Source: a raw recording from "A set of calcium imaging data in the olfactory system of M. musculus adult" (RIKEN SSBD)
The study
Two-photon GCaMP calcium imaging in living adult mice, of olfactory sensory neurons (cell bodies in the epithelium, axon terminals in the bulb) and of mitral/tufted cell dendrites in olfactory bulb glomeruli, under controlled nasal airflow and odor presentation. Series vary airflow rate, odor, odor dilution, and periodic versus continuous flow.

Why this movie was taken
It is one trial (field anterior4, trial 4) of the airflow-rate series, at rate 200 (probably mL/min). GCaMP (variant not recorded) in mitral/tufted dendrites brightens when calcium rises. Both panels show the same 509 x 509 µm field, 1.99 µm per pixel. Left: fluorescence in gray, fixed contrast, lightly smoothed. Right: dF/F against the 0-9 s mean, 4 µm blur; black no change, red +30%, yellow +80%, white +150% or more, blue -25%, cyan -50%. 104 frames, 0.429 s apart, 0.0 to 44.2 s of a 45 s recording. Stimulus times are not recorded; onset near 13 s is only inferred from other sampled trials, and the end is unknown. A 3-frame running mean blurs timing; motion and bleaching are uncorrected, detector offset is not subtracted, and sniffs are not resolved; flicker or banding may be aliasing.

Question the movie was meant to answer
Does mitral/tufted dendrite fluorescence in this field change during the nasal airflow trial and, if so, where, when and in which direction?

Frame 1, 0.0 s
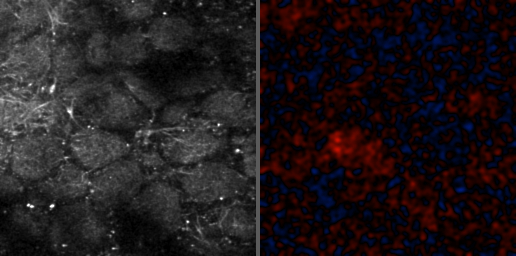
The mouse's olfactory bulb is seen here at its glomerular layer, where mitral and tufted cells spread their apical dendrites into tufts. Each rounded, finely textured territory, roughly 80-120 µm across, is probably one glomerulus, and GCaMP-filled dendritic processes run between and into several of them. The dark gaps probably hold unlabelled periglomerular cells and blood vessels.

From other work, the sensory axons entering a glomerulus express the same odorant receptor and release glutamate onto these tufts, while local interneurons restrain both sides of the synapse. Depolarisation admits calcium through NMDA receptors and voltage-gated channels, so GCaMP reports excitation of the tuft. Many sensory neurons also respond to air pressure, and airflow alone drives about half of glomeruli in other preparations (PMC13116878). This trial tests which ones change, and in which direction.

For now the network is near rest, with most glomeruli showing only fine-grained fluctuation around their 0-9 s mean. One glomerulus left of the middle of the field is the main exception: its tuft sits about 10-20% above that mean, a little more at its core, spilling weakly into its neighbours. Its confinement argues against bleaching alone and suggests spontaneous or breathing-driven input, though slight tissue movement could contribute. Because this frame belongs to the baseline, it says nothing yet about the airflow response.

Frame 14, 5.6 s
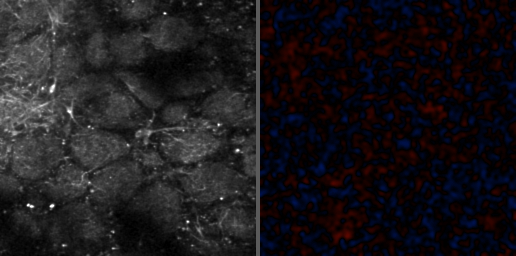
The mitral and tufted dendrites settle into a quiet baseline, with no glomerulus holding raised calcium. The tuft that stood out at the start is back near its mean within about 0.9 s and does not light up again in this interval. A brief spontaneous or breathing-linked burst could fade that fast, because tuft calcium and GCaMP fluorescence can fall within a second once input stops.

The labelled cell bodies and dendrites around that glomerulus stay in place and do not clearly sharpen over the same moment, so sideways movement is an unlikely cause. A very small change in depth cannot be excluded.

Since then, only faint patches have come and gone in different places, most recently over a dim glomerulus at the field's lower edge, where the signal is about 4% above its mean. None is stronger than the surrounding flicker. The unchanged dendritic architecture gives a fair resting reference before the inferred airflow onset.

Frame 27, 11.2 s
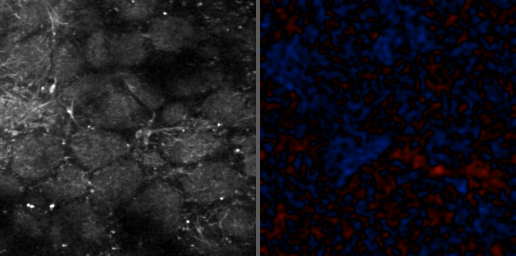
The mitral and tufted dendrites remain close to rest, and no glomerulus mounts a large calcium rise before the inferred airflow onset. One small tuft at the lower left lifts by about 4% near 6.4 s and is back by 7.3 s, which could be brief spontaneous input. The upper-left glomerulus slips from about 3% above its mean at 6.0 s to about 4% below it at 7.3 s and then stays mildly low, probably through weaker ongoing input, bleaching or drift.

The most persistent rise, from about 9.4 s, follows a dendritic process entering the lower-right glomerulus, but a curved dendrite beside it dims. Such paired gain and loss fits a slight local shift through the focal plane better than synaptic excitation, although the field as a whole moves sideways by no more than about 0.2 µm.

By 11.2 s a whole glomerulus left of the central cell body dips by about 5%. Reduced sensory input or interneuron inhibition could do this, but it appears only now and may not last.

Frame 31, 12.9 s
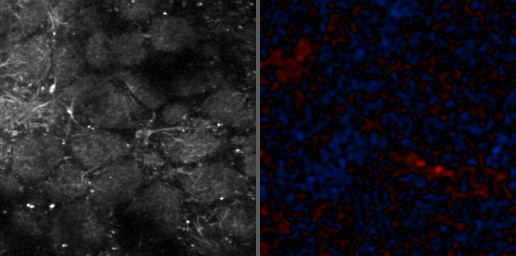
The mitral/tufted network is still at rest, with only small local wandering of tuft calcium just before the inferred airflow onset. The tuft of the upper-left glomerulus lies about 4-5% below its 9 s mean until 11.6 s, is near it at 12.0 s, and stands about 2-3% above it at 12.4 and 12.9 s. That gain is no larger than the same tuft's excursion near 6 s, so spontaneous or breathing-linked input is likelier than airflow, and a small focal shift remains possible. The reversal argues against bleaching as the main cause of this glomerulus's earlier dip.

Left of the central cell body, the whole-glomerulus dip breaks into weak patches, so it gives little support for sustained inhibition. A small glomerulus at the lower left, just below the left-central tufts, instead slips about 4% below its mean from 11.6 s and stays there as a unit. This dip precedes any broad excitation, so lateral inhibition from driven neighbours cannot explain it; weaker ongoing sensory input or a small focal change could. The line along the lower-right process persists, still more like displacement than a tuft response.

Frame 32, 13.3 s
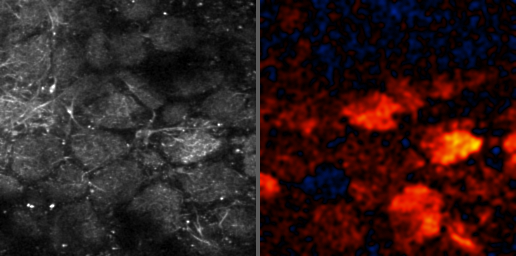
Airflow-driven input has probably now reached the bulb, because several mitral/tufted tufts gain calcium together within about 0.4 s. The glomerulus just right of the central cell body responds most, averaging about 50% above baseline and over 60% in places, and its dendrites also brighten in the raw fluorescence. The glomeruli above-left of and below that cell body rise about 30%, up to 40%, as do partial territories at both side edges. A repeat trial of this field recruits the same tufts at the same time, which fits a timed stimulus better than a chance breath. The dendritic architecture stays in place and the rises follow glomerular borders, so synaptic excitation fits better than focal shift. Frame averaging may understate their speed and size, or show them a frame early.

The weaker rise between them could be mild recruitment or out-of-focus neuropil. The small lower-left glomerulus stays about 4% below its mean as a unit, as it has since before the onset, so its dip stands out now only because its neighbours brighten and is not evidence of airflow-driven inhibition.

The upper-left tuft has lost most of its small earlier gain while others ignite, as expected if that gain was unrelated to the airflow.

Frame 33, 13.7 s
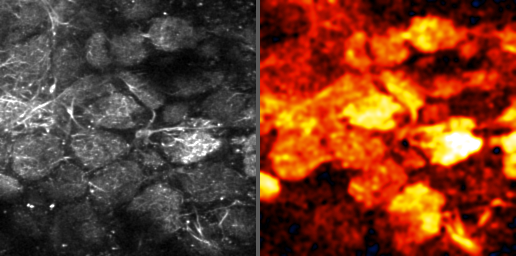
Excitation now spreads from the few early tufts to most of the mitral/tufted network, with about 60% of the field more than 20% above baseline. The glomerulus right of the central cell body averages nearly 150%, the one above-left nearly 100%, and the one below about 70%. The isolated upper-right glomerulus was flat at 13.3 s and now stands near 70%, while its smaller neighbours and most left-central tufts gain roughly 40-70%.

Because frame averaging treats all tufts alike, this second group probably rises about one frame later. Less sensitive sensory axons, slower local stimulus delivery or spread through external tufted cells could each explain the delay. The dendrites hold their positions and dark gaps still separate many tufts, so synaptic calcium entry fits better than movement, although out-of-focus neuropil may add to the broad rise.

The small lower-left glomerulus climbs from about 4% below its mean to just above it, and the larger one beneath it gains only about 13%. Their near-silence probably means weak airflow input, since a tuft being strongly inhibited should not rise as its neighbours ignite.

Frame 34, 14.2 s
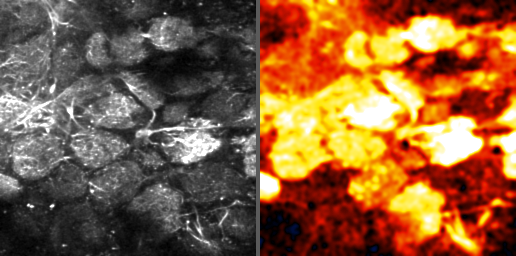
The mitral/tufted tufts continue to load with calcium, and the later-recruited glomeruli are now catching up. Left-central tufts roughly double their rise to about 90-125%, while the upper-right glomerulus and the one above-left of the central cell body reach about 150% or more. The tuft right of that cell body is now at the display ceiling across most of its territory, so its peak cannot be read. Frame averaging would stretch even an abrupt onset over these frames.

The glomerulus below gains only modestly, to about 100%. Despite starting early, it is slowing first, perhaps because input adapts or periglomerular inhibition limits it.

The central cell body and the process linking it to the right-hand tuft also brighten, so excitation probably reaches the soma, possibly through spikes. The large upper-left territory lags at about 40%, with a sharp border. Two lower-left glomeruli rise only about 10-14%, and one in the corner of the field not at all. Such contrasts favour glomerulus-specific input over a uniform out-of-focus glow.

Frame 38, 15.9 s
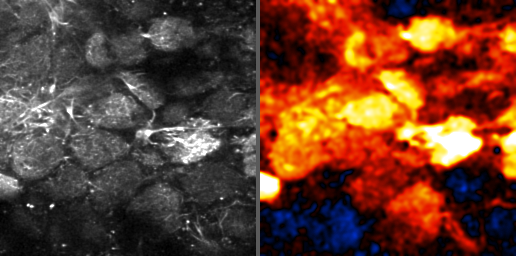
The mitral/tufted network passes its calcium peak near 14.6 s, then most tufts lose signal quickly, by different amounts. The left-central tufts reach roughly 115-145%, then fall to about 30-60% by 15.9 s, while the large upper-left territory returns nearly to baseline. Receptor adaptation, periglomerular inhibition or weakening airflow could each reduce input, and GCaMP decay would lag behind it.

The tuft right of the central cell body and the glomerulus at the lower-left edge exceed 200% at the peak. They stay at the dF/F display ceiling, but their raw fluorescence is already falling, more slowly than in most tufts, which suggests stronger or longer input. The central cell body peaks with the tufts at 14.6-15.0 s and is dimming by 15.9 s, so somatic calcium follows its tuft without a clear delay.

The larger lower-left glomerulus, about 14% up at 14.2 s, crosses its mean by 15.0 s and sits near 10% below it at 15.9 s; its corner neighbour and patches at the lower right sink too. Excitation followed by suppression could come from lateral inhibition. However, glutamate imaging on these tufts during odor found that most calcium suppression accompanies reduced glutamate input (PMC8059884), so weaker tonic sensory drive is at least as plausible.

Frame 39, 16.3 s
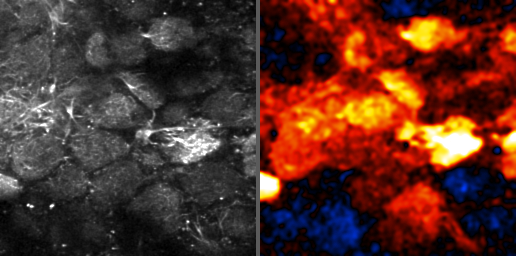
Most mitral/tufted tufts keep losing calcium, so the network is narrowing from broad recruitment to a few strongly driven glomeruli. Over this 0.4 s the tufts left and above-left of the central cell body fall from roughly 105% to 70-80%, and the left-central group drops to about 20-60%. Indicator decay alone could pace such a fall once input weakens. The tuft right of that cell body keeps its core at the display ceiling while its margins slip below it, and its raw fluorescence is falling, so this glomerulus is past its peak even if it still receives input.

The central cell body dims along with its dendrite, in step with the tuft they serve.

Below the right-hand tuft, a neighbouring territory sinks to about 11% below baseline as a more coherent patch, and the larger lower-left glomerulus stays low at about 12%. Lateral inhibition outlasting the excitation could explain this, as could reduced tonic input, but fading out-of-focus glow may simply unmask an existing dip.

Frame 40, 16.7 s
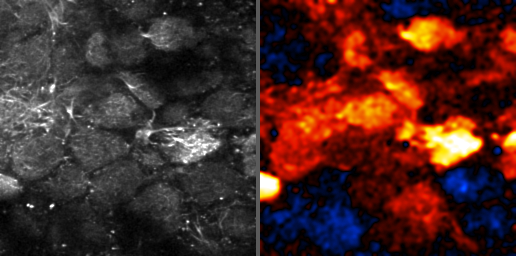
The mitral/tufted network keeps relaxing, with no tuft newly recruited. Over 0.4 s the tufts left and above-left of the central cell body drop from about 70-80% to 55-60%, the left-central group falls to about 10-40%, and the upper-right glomerulus fades too. These shared losses fit calcium clearance and GCaMP decay after input weakens, though adaptation or periglomerular inhibition may have weakened it.

The tuft right of the cell body and the lower-left edge glomerulus still hold cores near the display ceiling. Their larger peaks would take longer to decay, so persistence alone does not prove continuing input.

Below-baseline signal deepens to about 14% in the territory under the right-hand tuft, holds near 12% in the larger lower-left glomerulus, and spreads in patches through the upper-left territory. Lateral inhibition or reduced tonic input remains possible, but the upper-left tuft was often a few percent low before airflow, so it may simply be returning to that level.

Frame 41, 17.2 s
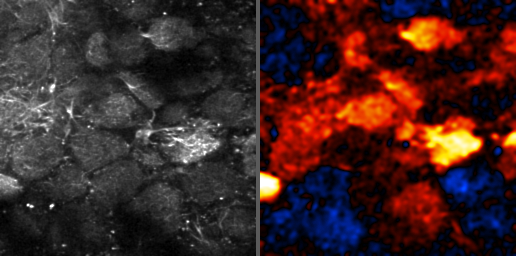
The mitral/tufted tufts go on shedding calcium, and suppression is becoming easier to see beside them. The small glomerulus between the left-central tufts and the larger suppressed lower-left one held only scattered below-baseline patches at 16.7 s; it now sits about 4% below baseline across most of its territory. Its border with the still-elevated tuft beside it is sharp, which favours a glomerulus-specific cause over uniform bleaching. Inhibition through periglomerular or short-axon cells, or reduced tonic sensory input, could produce this. It also dipped this much just before the airflow, so part of the dip may be that lower level emerging as excitation and out-of-focus glow fade.

The tuft right of the central cell body finally drops below the display ceiling over most of its core, to roughly 100-130%. It has lost about a fifth of its signal in 0.4 s, no more slowly than weaker tufts, so at this moment decay from a large peak is enough to explain it. The lower-left edge glomerulus remains at the ceiling and loses less than a tenth in raw fluorescence, so it probably still receives strong input. The tuft left of the cell body falls to about 45-55%, and the left-central group to roughly 5-40%.

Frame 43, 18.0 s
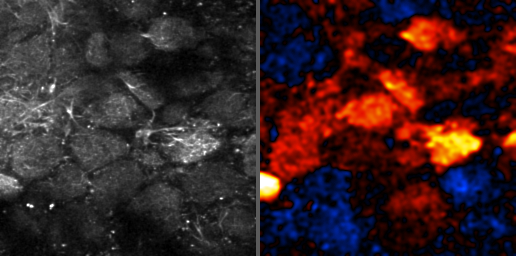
The mitral/tufted network enters a slower phase of recovery, and its tufts relax at different rates. The tuft right of the central cell body falls to roughly 50-95%, slowing as it goes, and the upper-right glomerulus and a small oval one left of it also lose signal clearly. The lower-left edge glomerulus holds near 150%. The tuft left of the cell body slips only to about 40-50%, the elongated one above-left stays near 45%, and the lowest left-central tuft gains slightly. GCaMP decay alone should give similar fractional losses, so this unevenness suggests that some glomeruli still receive weak airflow-driven input or clear calcium more slowly.

Below-baseline patches in the upper-left territory merge to fill most of it, and faint dips appear in a small glomerulus beside the upper-right one and above the right-hand tuft. The larger lower-left and lower-right dips no longer deepen, while the small lower-left one still does. A repeat trial of this field lowers the same territories at this time, so suppression linked to the airflow, by inhibition or reduced tonic input, fits better than random drift or movement. Bleaching could add only a small shared part.

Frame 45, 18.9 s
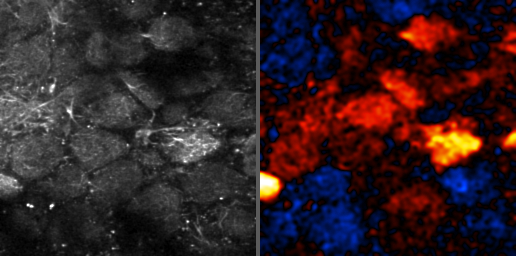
The mitral/tufted network loses calcium unevenly: most weakly active tufts fade while the strongest ones hold. The tuft right of the central cell body stays near 75% on average throughout, and the lower-left edge glomerulus slips only from about 150% to 135%. The tuft left of the cell body drops from about 40% to 30%, the left-central group reaches roughly 5-25%, and the upper-right and elongated above-left tufts also dim.

Most of this loss comes after 18.5 s, following a near-pause in which one left-central tuft briefly gained, so recovery is not a smooth indicator decay. A brief breathing-linked or airflow-driven input could have slowed it, though the sniffs are not resolved. The right-hand tuft's hold suggests continuing input to that glomerulus.

The dips below the right-hand tuft and in the larger lower-left glomerulus do not deepen as neighbouring excitation fades. That weakens simple unmasking by fading glow and leaves steady lateral inhibition or reduced tonic input as the main candidates.

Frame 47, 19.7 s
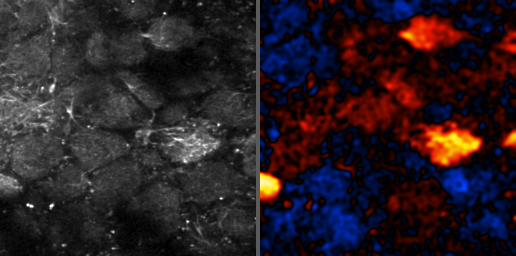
The mitral/tufted network splits further into glomeruli that stay active and glomeruli returning to rest. Over 0.8 s the tuft left of the central cell body falls by about half, from about 30% to 13%. The elongated one above-left drops to about 20%, and one left-central tuft reaches baseline with faint dips. The right-hand tuft, meanwhile, stays near 70% on average, and the upper-right glomerulus stops fading and even gains slightly, to about 30% overall and 40-50% at its core.

Indicator decay alone would not spare these two, so they probably still receive airflow-driven input, while input to the others has adapted, weakened or been inhibited. The lower-left edge glomerulus now loses signal too, from about 135% to 105%, yet remains the strongest. Early recruitment does not predict persistence: the glomerulus below the cell body responded among the first and is now near 5%, whereas the upper-right one joined later and lasts.

The lower-left dips and the one under the right-hand tuft hold their depth, near 10-15%, as the weak tufts fade, which argues against a uniform loss of fluorescence across the field.

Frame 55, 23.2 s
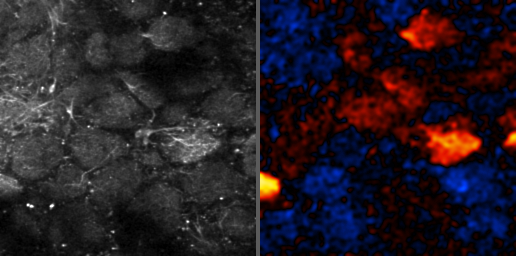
Several mitral/tufted tufts are briefly re-excited, so the network is not simply decaying to rest. The tuft left of the central cell body climbs from about 13% to 24% near 21.0 s, with the elongated one above-left reaching about 28%. The glomerulus below the cell body and one left-central tuft also lift slightly. The largest recovery is in the right-edge glomerulus, which falls to about 40% at 20.6 s and climbs to about 75% by 21.9 s. By 23.2 s most of this gain is gone.

A breathing-linked or airflow fluctuation could have delivered a small pulse of sensory input. The right-hand tuft instead sags from about 70% to 55% by 20.6 s and then roughly holds until 22.7 s, and the upper-right one sags as well, so the pulse was glomerulus-specific rather than a field-wide brightening. Their input is probably adapting or weakening.

A thin process below the left-hand tufts sharpens by 22.7 s, so a slight focal shift may contribute to the faint new dip beside it. It follows the rebound and is unlikely to have caused it. The established lower-left and lower-right dips persist at similar depth, as steady inhibition or reduced tonic input would predict.

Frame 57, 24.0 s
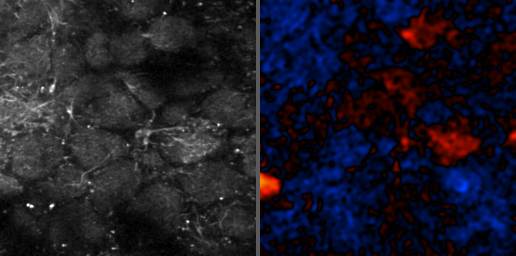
The persistently driven mitral/tufted tufts now lose calcium together, so the sensory input sustaining them has probably dropped sharply. After holding near 55% for about 2 s, the right-hand tuft falls from roughly 47% to 16% within 0.9 s. The lower-left edge glomerulus, no longer at the ceiling, drops from about 90% to 40%, and the upper-right one to about 10%, a little more at its core. The right-edge tuft collapses with them, and the weak central tufts fade as well, most of them below 10%.

Losses of half to three-quarters in the strongest tufts fit indicator decay after input stops, whereas gradual adaptation should not accelerate in separate glomeruli at once. Airflow offset near 23 s would explain it. That time is inferred, but a repeat trial of this field collapses within about one frame of this one, which favours a timed stimulus end over a chance pause in breathing. The central cell body and the process beneath it sharpen slightly, so a small focal shift may add to the loss.

The dips persist beside the collapsing tufts, so whatever holds them down has not yet clearly lifted.

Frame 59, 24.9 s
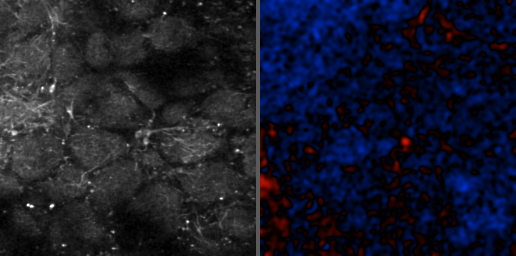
The mitral/tufted tufts finish giving up the airflow-period calcium signal almost together, which strengthens the case that their sensory input stopped shortly before 24 s. The right-hand tuft falls from about 16% to 5% at 24.5 s and is at baseline by 24.9 s. The upper-right and central tufts also reach baseline or just below, while the lower-left edge glomerulus, which started highest, still holds roughly 15-20%. Calcium clearance and GCaMP decay could produce this sequence.

As the driven tufts collapse, suppression lifts at the lower left: the corner glomerulus goes from about 6% below its mean to 5% above it, and the larger one beside it from 8% below to nearly level. A repeat trial shows the same reversal at this time. Release from inhibition or the return of tonic sensory input would do this; bleaching would not. The dip below the right-hand tuft lags, still near 12%, so release is not simultaneous.

The rest of the field settles a few percent below its old mean, especially in the upper-left territory, through bleaching, a focal shift or reduced tonic input. A bright spot near the left edge and thin streaks around the upper-right tuft suggest slight movement, so the small spot beside the central cell body may be displacement rather than somatic calcium.

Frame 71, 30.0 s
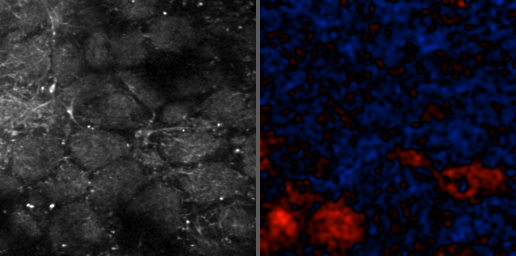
A few mitral/tufted tufts gain calcium slowly after most of the network has gone quiet, so recovery from airflow is giving way to a late, selective excitation. The two lower-left glomeruli that dipped during the airflow continue the climb they began as the driven tufts collapsed: the corner one reaches about 14% by 25.7 s and 20% by 27.5 s, and the larger one about 16% by 30.0 s. The territory below the right-hand tuft crosses from below baseline to above it near 26.2-26.6 s and reaches about 11% by 29.2 s. A smaller lower-left territory lights faintly near 28.3 s, then fades.

Rebound after suppression is the most direct reading, since glomeruli that had dipped now overshoot; slower central feedback or renewed breathing-driven input could also produce rises spread over seconds, unlike the abrupt onset near 13 s. The lower-left rises recur in a repeat trial of this field, which ties them to the end of the stimulus. Glomerular borders and brighter raw fluorescence in these tufts favour calcium entry. However, the central cell body's bright spot disappears by 29.2 s and a small territory beneath it lifts at 30.0 s, so a focal shift may contribute elsewhere.

The reversal below the right-hand tuft makes bleaching an unlikely cause of its earlier dip.

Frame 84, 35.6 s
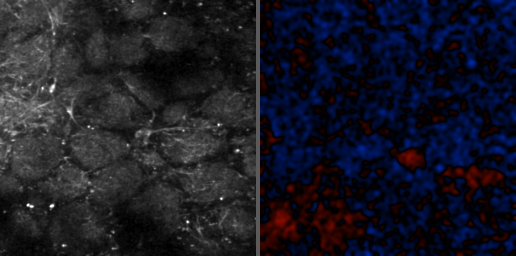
The late-excited mitral/tufted tufts give their calcium back slowly, while most of the network stays quiet, slightly below its resting mean. The two lower-left glomeruli slip from about 20% and 16% to about 10% and 5-7% over more than 5 s. The airflow-period signal lost half or more within 1 s, so GCaMP decay alone cannot set this pace. Their input, or a rebound drive within the bulb, probably tapers gradually. The smaller territory above them stays weakly and patchily active until about 34.8 s.

Below the right-hand tuft, the rise shrinks by 30.9 s toward the upper part of its territory, then holds near 5%, about 10% in its brightest part. Uneven dendritic activation or a small focal offset could explain that partial pattern.

The small glomerulus beneath the central cell body behaves differently: its signal fades by about 31.8 s and returns as a compact rise of roughly 10-15% at 35.6 s. The cell body and dendrite above it look much the same, so brief spontaneous or breathing-linked input now seems likelier than the focal shift I suggested, though one frame is thin evidence.

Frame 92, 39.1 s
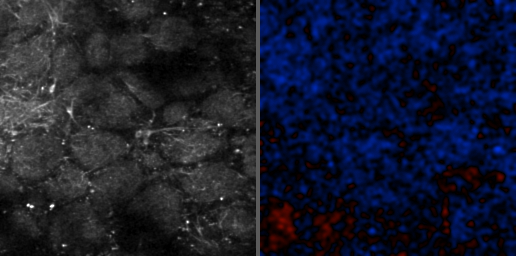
The mitral/tufted network sinks further into quiet, with late activity now mostly confined to the lower left. The small glomerulus beneath the central cell body holds its compact rise at 36.0 s, then is back at or below baseline by 36.9 s while the cell body and dendrite above it look unchanged. A short burst of spontaneous or breathing-linked input, followed by indicator decay, would fit, although frame averaging could stretch a single-frame event to this length.

The two lower-left glomeruli now separate: the one nearer the edge keeps a core near 15%, while its neighbour breaks into weaker patches by 39.1 s. Unequal fading suggests their late drives taper independently.

Below the right-hand tuft, the remaining rise is a thin band, flanked by a small dip near 37 s, and a linear gain appears beside a dip in the lower-right glomerulus at 39.1 s. Small displacement now seems likelier there than uneven dendritic activation. The mild deepening of the upper-left dip fits bleaching, drift or reduced tonic input.

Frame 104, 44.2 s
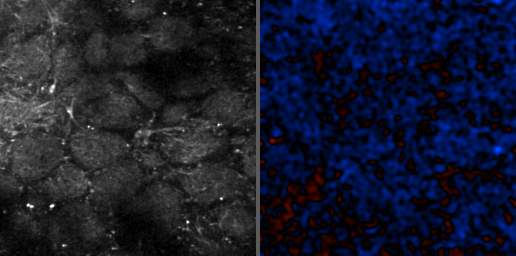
The mitral/tufted network ends the trial quiet, with small local calcium rises in place of any second broad response. The small round glomerulus above the right-hand tuft starts to lift at 40.8 s, reaches about 10% near 41.2 s, stays mildly raised until about 42.9 s, and is gone by 44.2 s. The small glomerulus beneath the central cell body rises by only a few percent over the same period, weaker than its earlier episode. Spontaneous or breathing-linked input could drive both, although focal shift remains possible.

The two late-excited lower-left glomeruli keep a faint signal, about 5% or less, until about 41.6 s, then fade unequally to scattered patches. The smaller territory above them lifts faintly in patches at 44.2 s, too late to test whether it lasts.

The mild dip across the upper-left becomes patchier after 39.9 s, so bleaching alone does not explain its earlier deepening. The thin band below the right-hand tuft and a paired bright spot and dip at the left edge fit residual displacement.

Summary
In each glomerulus, sensory axons sharing one receptor excite mitral/tufted tufts, while interneurons shape the response. GCaMP reports the resulting calcium entry. Before 13 s the network was near rest, with only local fluctuations of a few percent after the first second. At 13.3 s several tufts gained calcium together, probably through airflow-driven input. By 13.7 s most had joined, and the network peaked near 14.6 s, when about three-quarters of the field was over 20% up and the strongest tufts exceeded 200%.

Most tufts then relaxed quickly, by 17.2 s leaving a few strongly active glomeruli beside others 10-15% below baseline. Adaptation or interneuron inhibition could explain this narrowing. The right-hand, upper-right and both edge tufts stayed active until a shared fall starting near 23.2 s, probably when input dropped, and most signal was gone by 24.9 s. As it fell, the suppressed lower-left glomeruli reversed, rose above their mean and stayed up by 15-20% near 30 s, fading to about 42 s. By 44.2 s the network was quiet, a few percent below its starting mean.

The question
Yes: mitral/tufted dendrite fluorescence changes strongly, mainly upward. The rise begins at 13.3 s, within a frame, and reaches most glomeruli by 13.7 s, strongest right of the central cell body and at the two side edges. From about 16 s persistent rises coexist with dips of about 10-16% at the lower left and below the right-hand tuft. The 24.0 s frame shows the late shared fall, and from 24.5 s the lower-left dips turn into small rises.

The movie clearly answers where fluorescence changes, when and in which direction. Without stimulus times, airflow remains an inferred cause, but a repeat trial of the same field shows the same onset, the same glomerular pattern of rises and dips, and nearly the same offset. Tissue moves sideways by no more than about 0.5 µm, so movement and drift cannot account for the main pattern, though slow bleaching of a few percent and small focal shifts may colour the weakest dips. Neither trial can show dependence on flow rate.

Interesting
1. Early recruitment did not predict persistence: the glomerulus below the central cell body responded early and faded, whereas the upper-right one joined later and lasted. Receptor adaptation or local inhibition may differ between glomeruli. I am fairly confident of the pattern, less so of its cause. Imaging glutamate release and tuft calcium together over repeated trials would separate them.

2. Two lower-left glomeruli dipped during the response and rose above their mean as the driven tufts collapsed, in this trial and its repeat; the territory below the right-hand tuft followed about 2 s later here. This could be inhibition followed by rebound, or loss and return of tonic sensory input. Glutamate imaging elsewhere found that tuft suppression usually accompanies reduced glutamate (PMC8059884), which favours the second. Confidence is high in the lower-left pattern, low in its cause. Glutamate imaging here, then local GABA-receptor block, would test it.

3. Near 21-22 s several fading tufts briefly recovered, most of all the right-edge one, while the right-hand and upper-right tufts sagged. Breathing may re-excite some glomeruli selectively. Confidence is low, from one episode. Faster imaging with respiration recording, compared with artificially paced nasal airflow, would show whether such pulses follow sniffs.

